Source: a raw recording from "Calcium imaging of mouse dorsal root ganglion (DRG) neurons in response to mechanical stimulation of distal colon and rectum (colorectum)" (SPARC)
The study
The authors record calcium signals in mouse dorsal root ganglion (DRG) neurons, ex vivo with the colorectum still attached, to characterise how colorectal afferents respond to mechanical and chemical stimuli and where they lie in thoracolumbar and lumbosacral ganglia.

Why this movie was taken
It is one of many recordings, made ganglion by ganglion under mechanical stimulation. This is the T12 DRG of a female mouse, 18.2 weeks, saline group. VGLUT2 sensory neurons express GCaMP6f (brighter when calcium rises); widefield. The stimulus, read from the file name, is probably graded colorectal distension (steps from 15 to 60 mmHg); onset times are not recorded. Only a small share of a ganglion's neurons serve the colon. Top: fluorescence as deposited, reduced in size. Bottom: same field, aligned, showing each spot's rise over its baseline relative to its surroundings (black none, white 4%), lightly smoothed; it hides field-wide changes, and focus shifts, movement, debris or dust can light it up. 175 frames, 0 to 34.8 s, one in 12 of 2100 kept, so brief events can be missed. Scale not recorded. Not chosen for content; may be uneventful.

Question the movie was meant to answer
Do any neurons in this ganglion change their calcium signal during the recording, and if so where and when?

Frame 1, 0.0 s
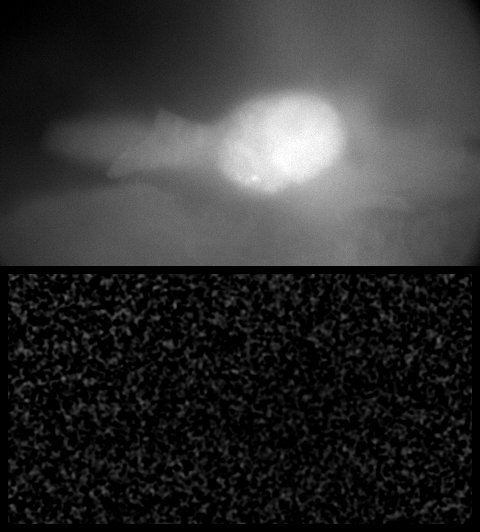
The T12 dorsal root ganglion is the bright oval body, packed with the cell bodies of sensory neurons. The dimmer band leaving one end is probably its nerve or root, where thin GCaMP6f-filled axons hold far less indicator than the somata; the frame doesn't show whether it leads to the periphery or the cord. VGLUT2 marks most glutamatergic sensory neurons, so the colonic afferents, a small minority here, share their glow with many neurons serving skin, muscle and other organs.

If the colorectum is distended, stretch should open mechanosensitive channels in afferent endings, and spikes should travel along the axons and invade the somata. There, voltage-gated calcium channels open and GCaMP6f brightens, rising within tens to hundreds of milliseconds and decaying more slowly. Graded pressure could thus separate low-threshold from high-threshold afferents.

At present the ganglion shows no evoked activity: the change map holds only fine speckle, no more inside the ganglion than outside. Its strong glow is resting indicator plus tissue autofluorescence and out-of-focus light, which blurs most single cells. A few bright points at one margin may be neurons with high expression or resting calcium, or merely autofluorescent material; only a change over time would tell.

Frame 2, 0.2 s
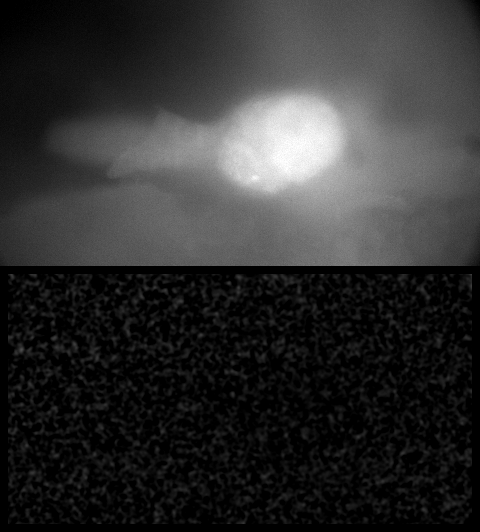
The ganglion's neurons stay at rest over this fifth of a second: no soma-sized spot rises above its surroundings, and the change map's speckle only gets fainter, alike over the ganglion, the nerve or root and the tissue around them. A drop shared by tissue with and without neuronal cell bodies points to camera noise rather than to calcium falling in cells.

The brightest point at the ganglion's margin keeps its glow, while its fainter neighbours look less distinct without any matching local change in the map, so this is probably noise or a slight focus shift. That steadiness still fits either a quiet, strongly expressing neuron or autofluorescent material.

The interval is long enough for GCaMP6f to begin reporting a burst of spikes, so strong firing in well-focused cells is unlikely here. Single spikes, or activity in deep, blurred somata, could still go undetected, and whether distension has begun is unknown.

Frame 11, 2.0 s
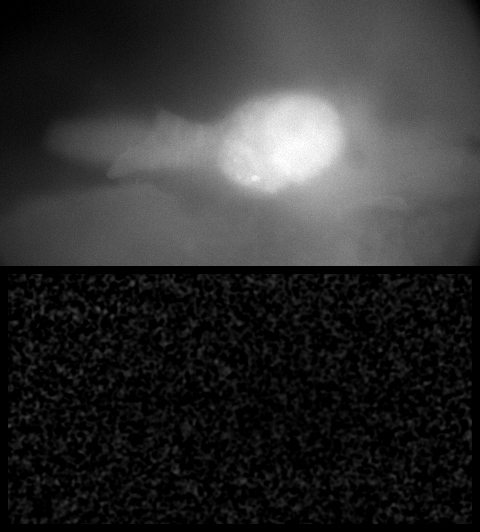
The ganglion's neurons stay quiet for nearly two more seconds: no soma among the packed cell bodies rises above the speckle. One weak spot does last, from about 0.4 to 1.8 s and strongest near 1.2 s, but it sits on the ganglion's outer edge beside the notch where the nerve or root joins. GCaMP6f signals usually outlast a burst by several hundred milliseconds, so this duration would suit a neuron. The steep brightness edge makes loose material or slight motion at least as likely, and whether it stays fixed will separate them.

Quiet inside the ganglion fits the low spontaneous firing known for most intact DRG neurons, which generally wait for input from their endings. Either distension has not begun, or no colonic afferent resolvable here has been driven hard enough. A neuron firing steadily throughout could also be hidden in its own baseline.

The small points at the ganglion's margin keep their sharpness and glow, so nothing yet tells a quiet, strongly expressing neuron from autofluorescent material.

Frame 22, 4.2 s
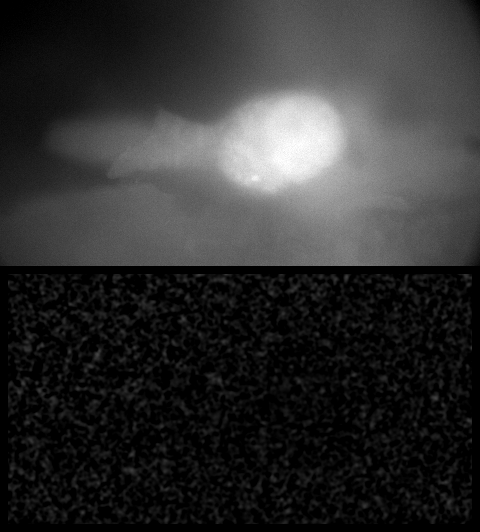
The ganglion's neurons remain at rest through 4.2 s, with no soma-sized rise among the cell bodies. The spot at the ganglion's edge doesn't stay where it was: it weakens and seems to slip along the margin into the notch, where a very faint patch remains at 4.2 s. A soma would rise and decay in one place, so this weakens the neuronal reading, although the trace runs close to the speckle.

The speckle itself is, if anything, weaker over the ganglion than over dimmer tissue. That is expected of photon noise, which is proportionally smaller where more light is collected, and not of firing neurons.

This quiet doesn't mean that each neuron's calcium is unchanged. In widefield, a responding soma sits in glow from cells above and below it, so a sizeable rise inside that cell could shrink to a small fraction of the light at its position. Weakly driven or deep colonic afferents could therefore be missed, while a strong response in a superficial soma should probably stand out.

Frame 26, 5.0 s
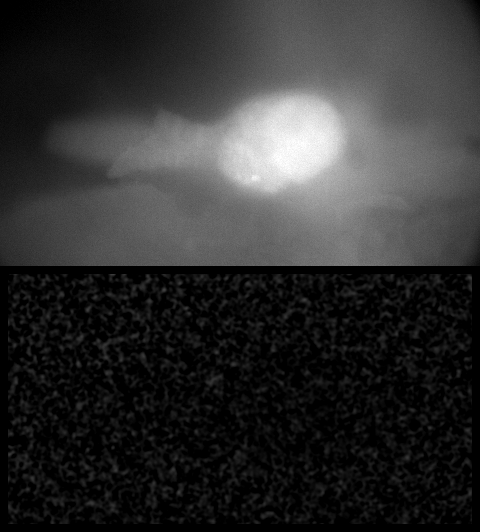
The ganglion's neurons still show no convincing calcium response. The one thing to watch is the very faint patch in the notch where the ganglion narrows into its nerve or root. It is barely above the speckle, yet it persists from 4.2 to 5.0 s and begins to strengthen.

A neuron could sit at that margin, and slow calcium buildup from weak firing would be sustained like this. The patch, though, lies on a steep edge between the bright ganglion and dim tissue, and it seems to have slipped along that edge over the preceding seconds, so loose material or slight edge motion is likelier for now. A rapid climb followed by a smooth decay in place would favour calcium. Elsewhere, no soma inside the ganglion stands out, so no strongly driven colonic afferent is detectable.

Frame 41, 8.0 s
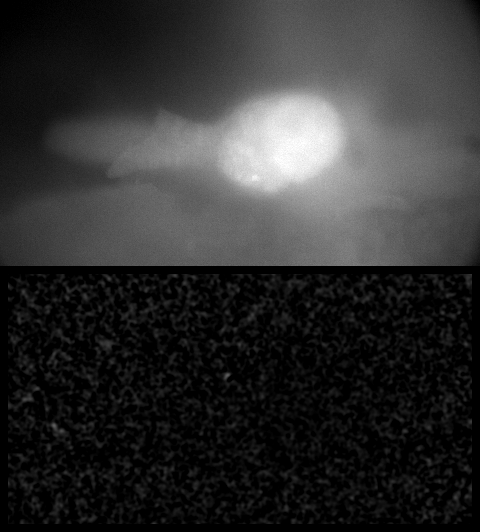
Distension may now be starting: from about 5.0–5.2 s the whole field shifts sideways by a barely measurable amount and holds there to 8.0 s, as if the attached colorectum were tugging on the tissue. Earlier recordings from this kind of preparation used 5 s steps of 15, 30, 45 and 60 mmHg [PMC6513768], so this could be the lowest step. No soma inside the ganglion rises with it, so no resolvable low-threshold afferent has been recruited.

The patch in the notch looks less like a cell. It sharpens into a compact spot by 6.0–6.4 s, weakens near 7.0 s and strengthens again at 7.6–8.0 s, displaced along the margin toward the ganglion. A soma is fixed in place, and a spike would cross this field within milliseconds, so loose material carried over the tissue fits better. Similar specks appear from about 7.0 s beside and beyond the far end of the nerve or root, where no ganglion somata are expected. Bath flow, perhaps disturbed by the same movement, is a reasonable guess.

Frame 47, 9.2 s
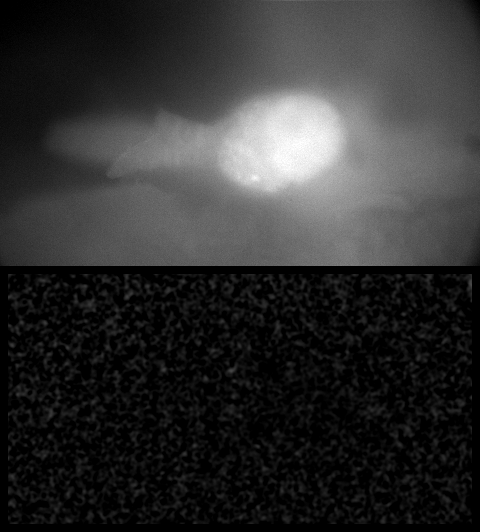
The ganglion's neurons still show no clear calcium response, although the tissue stays slightly displaced, as it would if a low distending pressure were being held. No soma rises and decays, so neither the onset nor the hold of this possible step has recruited a detectable colonic afferent.

The spot in the notch keeps creeping along the ganglion's margin. It holds until about 8.4 s, is nearly lost in the speckle at 8.6 s, then returns at 8.8–9.2 s slightly farther toward the ganglion. Fading over a few hundred milliseconds would suit GCaMP6f decay, but a soma firing again should brighten in the same spot. The specks near the far end of the nerve or root fade over the same period, though no ganglion somata are expected there. The field as a whole does not move while they travel, so material drifting in the bath explains them better than the tissue settling.

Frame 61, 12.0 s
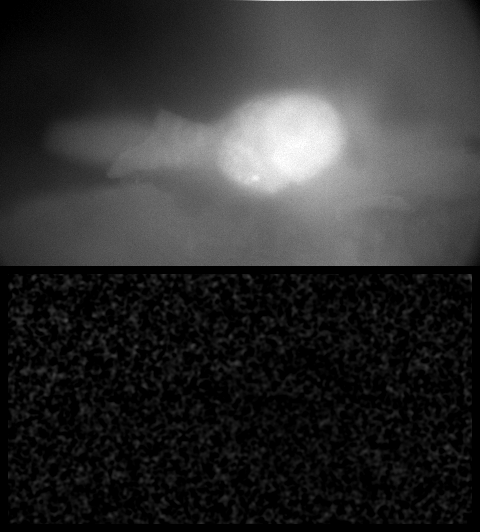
The tissue now appears to be released and pulled again, yet the ganglion's neurons stay quiet. The small sideways shift that began near 5.0 s relaxes between about 9.2 and 10.6 s, and a new one in the same direction begins at about 12.0 s. A hold of roughly 5 s followed by a short pause fits stepped colorectal distension, with the next pressure probably just starting; the movement is an indirect sign, since pressure is not recorded here.

No soma shows the rise and slower decay expected of evoked spiking, during release or at the new onset. If the first step was about 15 mmHg, no resolvable low-threshold colonic afferent answered it in this focal plane, although deep responders could have been missed.

The faint spot at the notch moves on along the ganglion's margin until about 9.8 s and is then lost, which fits drifting material and not an afferent that keeps firing.

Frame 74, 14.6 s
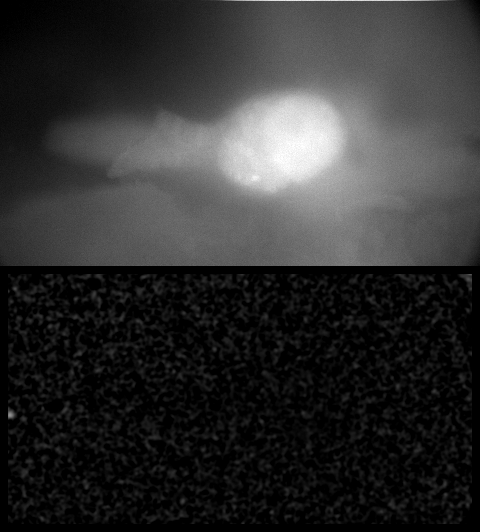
The ganglion's neurons stay at rest through 14.6 s even though the tissue is held in a second, slightly larger sideways shift that began near 12.0 s. If this is the second distension step, probably near 30 mmHg, it has so far recruited no detectable afferent: no soma rises and decays, the notch shows no renewed signal, and the bright marginal point holds its glow. Afferents with higher thresholds would still be silent, so the quiet can't show that T12 lacks colonic neurons.

The only distinct rise lies outside the ganglion, at the field's border well beyond the visible end of the nerve or root. It is faint by 14.2 s and compact at 14.4–14.6 s. No DRG somata are expected there, and because the tissue is so dim, very little extra light makes a noticeable percentage change. Drifting debris is therefore likelier than calcium entry; if it travels inward, that would support loose material.

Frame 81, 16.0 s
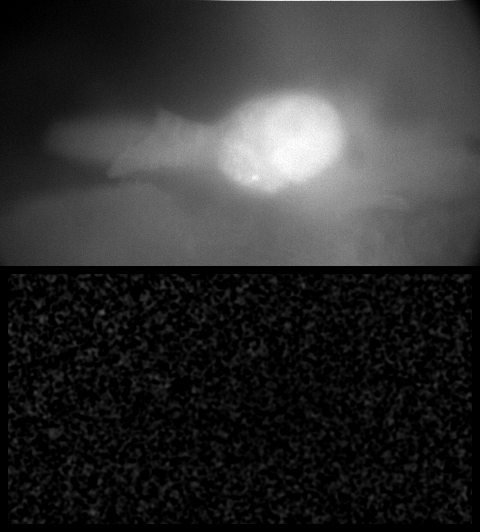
The ganglion's neurons remain at rest through 16.0 s while the second sideways shift of the tissue is still held. No soma rises and decays within the ganglion, the notch stays quiet, and the bright marginal point keeps its glow. If the hold marks a pressure near 30 mmHg, about 4 s of it has passed without a resolvable response, which argues against a strongly driven, slowly adapting afferent in focus.

The rise at the field's border did not decay in place as a calcium signal in a fixed cell would. It is nearly lost after 14.8 s, a fainter, more diffuse patch lies slightly inward at 15.0–15.2 s, and a barely visible one lies farther inward, still beyond the nerve or root, at 15.8–16.0 s. If these are one object, the inward travel supports loose material, probably carried by the bath and going out of focus. The last patch is close to the speckle, so that link is tentative. Axonal spikes would cross this distance within milliseconds.

Drift toward the ganglion also matches the earlier moving specks, making a non-neuronal origin for them more plausible.

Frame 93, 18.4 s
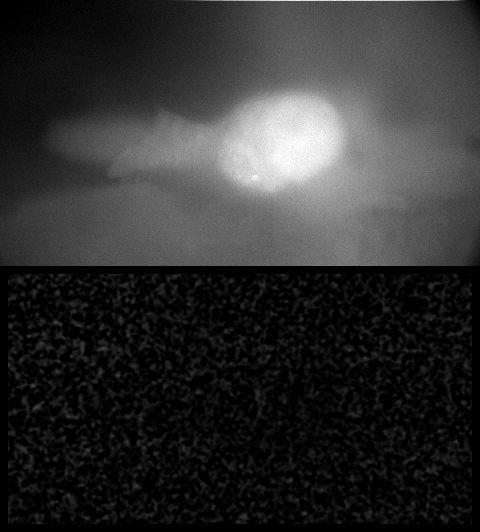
A third, stronger pull on the tissue begins at 18.0 s, but no neuron has clearly answered it by 18.4 s. The second shift relaxes between about 16.4 and 17.8 s; then the whole field jumps in the same direction to about twice the earlier distance. If these are distension steps, this is probably the 45 mmHg one, and pressures above about 20 mmHg are considered noxious to mice [PMC6513768], so high-threshold afferents could now be recruited.

The only hints inside the ganglion at 18.4 s are a thin streak and faint light beside it in the nerve-side half. They arrive with the movement, barely exceed the speckle and aren't soma-shaped, so a shifting edge explains them better than calcium. A soma responding here should brighten as a compact spot and stay in place while the tissue is held.

The release before this jump evoked nothing detectable either. The faint patch beyond the nerve or root can no longer be followed after 16.0 s, so it adds no further support for inward drift.

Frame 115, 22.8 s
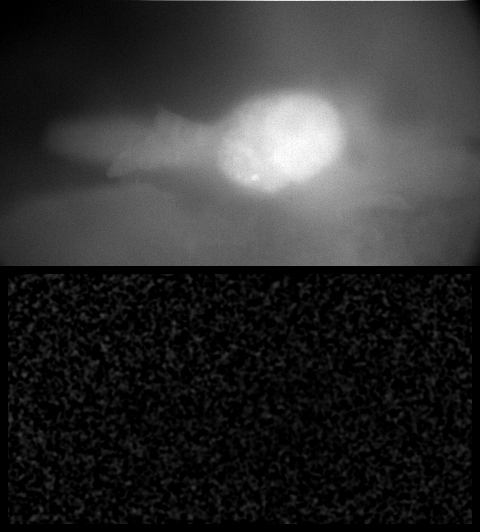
A neuron in the nerve-side half of the ganglion probably fires during the third pull on the tissue. A compact spot, well inside the margin, climbs from about 20.2 s, peaks at 21.0 s at roughly 0.7% above its surroundings, and has lost about half that height by 21.4 s. It is the strongest local change inside the ganglion so far, and it peaks while the field creeps only slowly, so a sudden shift doesn't explain it. Spikes invading a soma and opening its calcium channels, followed by clearance, would. The small size fits one active cell diluted by glow from many others.

The weak remainder until about 22.6 s is less certain, since the tissue is then displaced by about a tenth of the spot's width. At 22.8 s the field springs back, a hold of nearly 5 s that again fits a distension step.

The response starts about 2 s after the shift began, so a slow or high-threshold colonic afferent is possible, but so is spontaneous firing. In other mouse work, thoracolumbar neurons traced from the distal colon lie mainly in T13 to L1, with only a few in T10 to T12 [PMC11263295].

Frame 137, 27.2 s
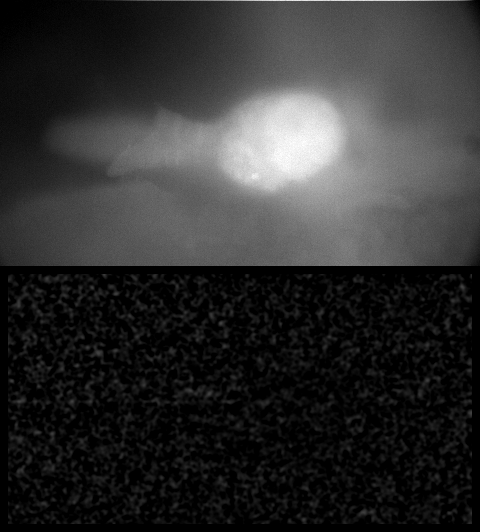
The same neuron probably fires again as the tissue is pulled a fourth time. After a quiet spell from 22.8 to 24.2 s, the field jumps at 24.4 s by its largest distance yet, and the spot in the ganglion's nerve-side half brightens in the same place within 0.2–0.4 s. It stays raised until about 26.0 s, then falls to a lower level. If the jump marks the highest pressure, probably 60 mmHg, a prompt rise would suit a high-threshold colonic afferent.

Movement contaminates this response, however. A fixed camera line runs through the spot and grows visible whenever the tissue is displaced, so the onset at the jump and the weak plateau to 27.2 s are partly artefact. The earlier peak at 21.0 s, which didn't coincide with a jump, is the better evidence that a neuron lies here.

The faint curved rise where the nerve or root joins the ganglion, from about 25.4 s, is also optical: a crescent on a ring-shaped shadow, probably dust that stays put while the tissue moves. It shouldn't be read as axonal calcium. The faint cross-bands in the nerve are unchanged from the start.

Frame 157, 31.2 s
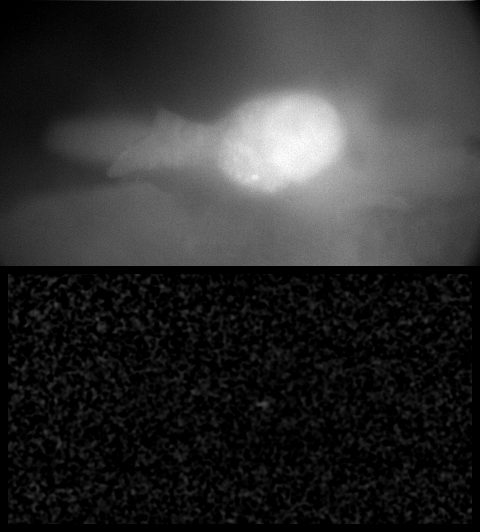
The neuron in the nerve-side half falls quiet and then fires again, this time after the tissue is released. Its spot stays weakly raised to about 28.8 s while the tissue is held, but that plateau can't be separated from the displacement artefact. At 29.2–29.4 s the field springs back and the spot is near the speckle until 30.2 s. It then climbs from 30.4 s to a peak at 31.2 s, again near 0.7% above its surroundings and in the same place as before.

This rise is hard to blame on motion, because the tissue is drifting slowly back toward rest while the spot brightens. Calcium entry during a burst fits better. The timing, about a second after release, isn't what a simple pressure response would give: an after-discharge, a response to colorectal recoil or contraction, or ongoing firing could each explain it.

The curved rise at the nerve or root fades with the release, as expected of stationary dust behind moving tissue. The nerve's cross-bands do not change, so they give no sign that its axons slackened.

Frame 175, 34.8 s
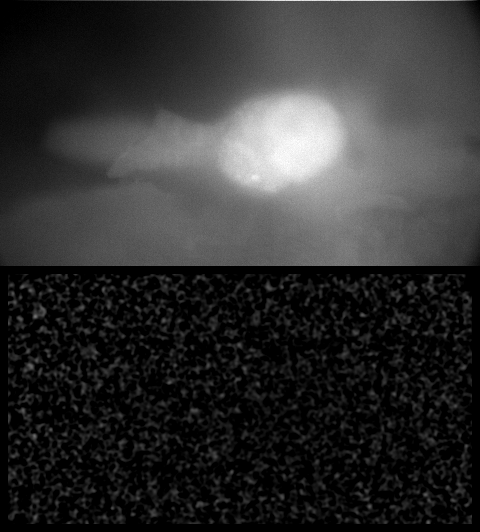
The neuron's third rise decays in place as calcium is pumped out or buffered. The spot is bright through 31.4 s, about two-thirds as strong from 31.8 to 32.6 s, and close to the speckle by 33.2–33.4 s; the pause in its fall could reflect a few more spikes. The tissue barely moves during this decay, so a change in calcium explains it better than displacement. Together with the peak at 21.0 s and the brightening from 24.4 s, this makes repeated firing of one neuron probable.

A second, much fainter patch lies at the ganglion's far margin, opposite the nerve. It is slightly raised from just before 31 s and lasts to about 34.4 s. It keeps its place, but it sits on a steep edge and is only a little above the speckle, so it is a weak candidate at best. No group of somata is recruited.

The speckle strengthens at 34.8 s, as at 0.0 s; noise at the recording's ends explains this better than calcium.

If the four tissue shifts mark pressure steps, the main responder fired during the third and fourth and again after release, which suits a high-threshold colonic afferent only partly. Ongoing or spontaneous firing remains possible.

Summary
Colonic afferents turn gut stretch into spikes that travel along their axons and invade the DRG somata, where calcium entry brightens GCaMP6f. Here the whole field shifts sideways four times, at about 5.0, 12.0, 18.0 and 24.4 s, each held for roughly 4–5 s and the later ones larger. Published recordings with this kind of preparation used 5 s steps of 15, 30, 45 and 60 mmHg [PMC6513768], and another distension recording of this ganglion shows the same shifts at nearly the same times. They therefore probably mark the pressure steps.

No soma clearly responded in the first two shifts. During the third, one neuron in the nerve-side half brightened and peaked at 21.0 s. It brightened again as the fourth began, at 24.4 s, and a third time after release, peaking at 31.2 s and decaying by about 33.4 s.

Moving specks in the notch (about 0.4–10 s) and beyond the nerve or root (7–9 and 14–16 s) were probably loose material. The curved rise at the nerve or root (about 25–29 s) was probably stationary dust revealed by tissue movement.

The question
Yes, probably: one neuron changed its calcium signal repeatedly. It lies inside the ganglion's nerve-side half and rose at 20.2–21.4 s (peak 21.0 s), from 24.4 to about 26.0 s, and at 30.4–33.4 s (peak 31.2 s), each time by roughly 0.7% over its surroundings. The first and third rises don't follow the tissue movement; the second begins with a jump and is partly contaminated by a fixed camera line. In a separate recording of this plane under mucosal shear, a spot at the same place also rose and decayed, between about 6 and 14 s, without this displacement artefact, which supports a real cell.

A second, much fainter spot at the far margin, from just before 31 to about 34.4 s, is only a weak candidate. No other soma responded convincingly. Deep, brief or weak responses could have been missed.

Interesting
1. The main responder was silent in the first two presumed steps, delayed in the third, prompt in the fourth and active again after release. It could be a high-threshold colonic afferent with after-discharge, or a neuron firing on its own. My confidence that it is neuronal is moderate to high, and that it is colonic, low to moderate. Repeated distension with logged pressure, and retrograde labelling from the colon, would test this.

2. The tissue shifts could serve as a clock for the unrecorded stimulus. Confidence that they mark distension is fairly high, but the pressure assigned to each is inferred. Aligning them with a pressure trace in new recordings, and distending with the nerve's calcium signals blocked, would separate movement from neuronal response.

3. The brightest marginal point kept its glow from 0 to 34.8 s. It could be a quiet neuron with high GCaMP6f expression or resting calcium, or autofluorescent material such as lipofuscin. I am confident it is steady but not of its identity. Imaging at a second wavelength and depolarising with high potassium would help: a viable neuron should brighten.

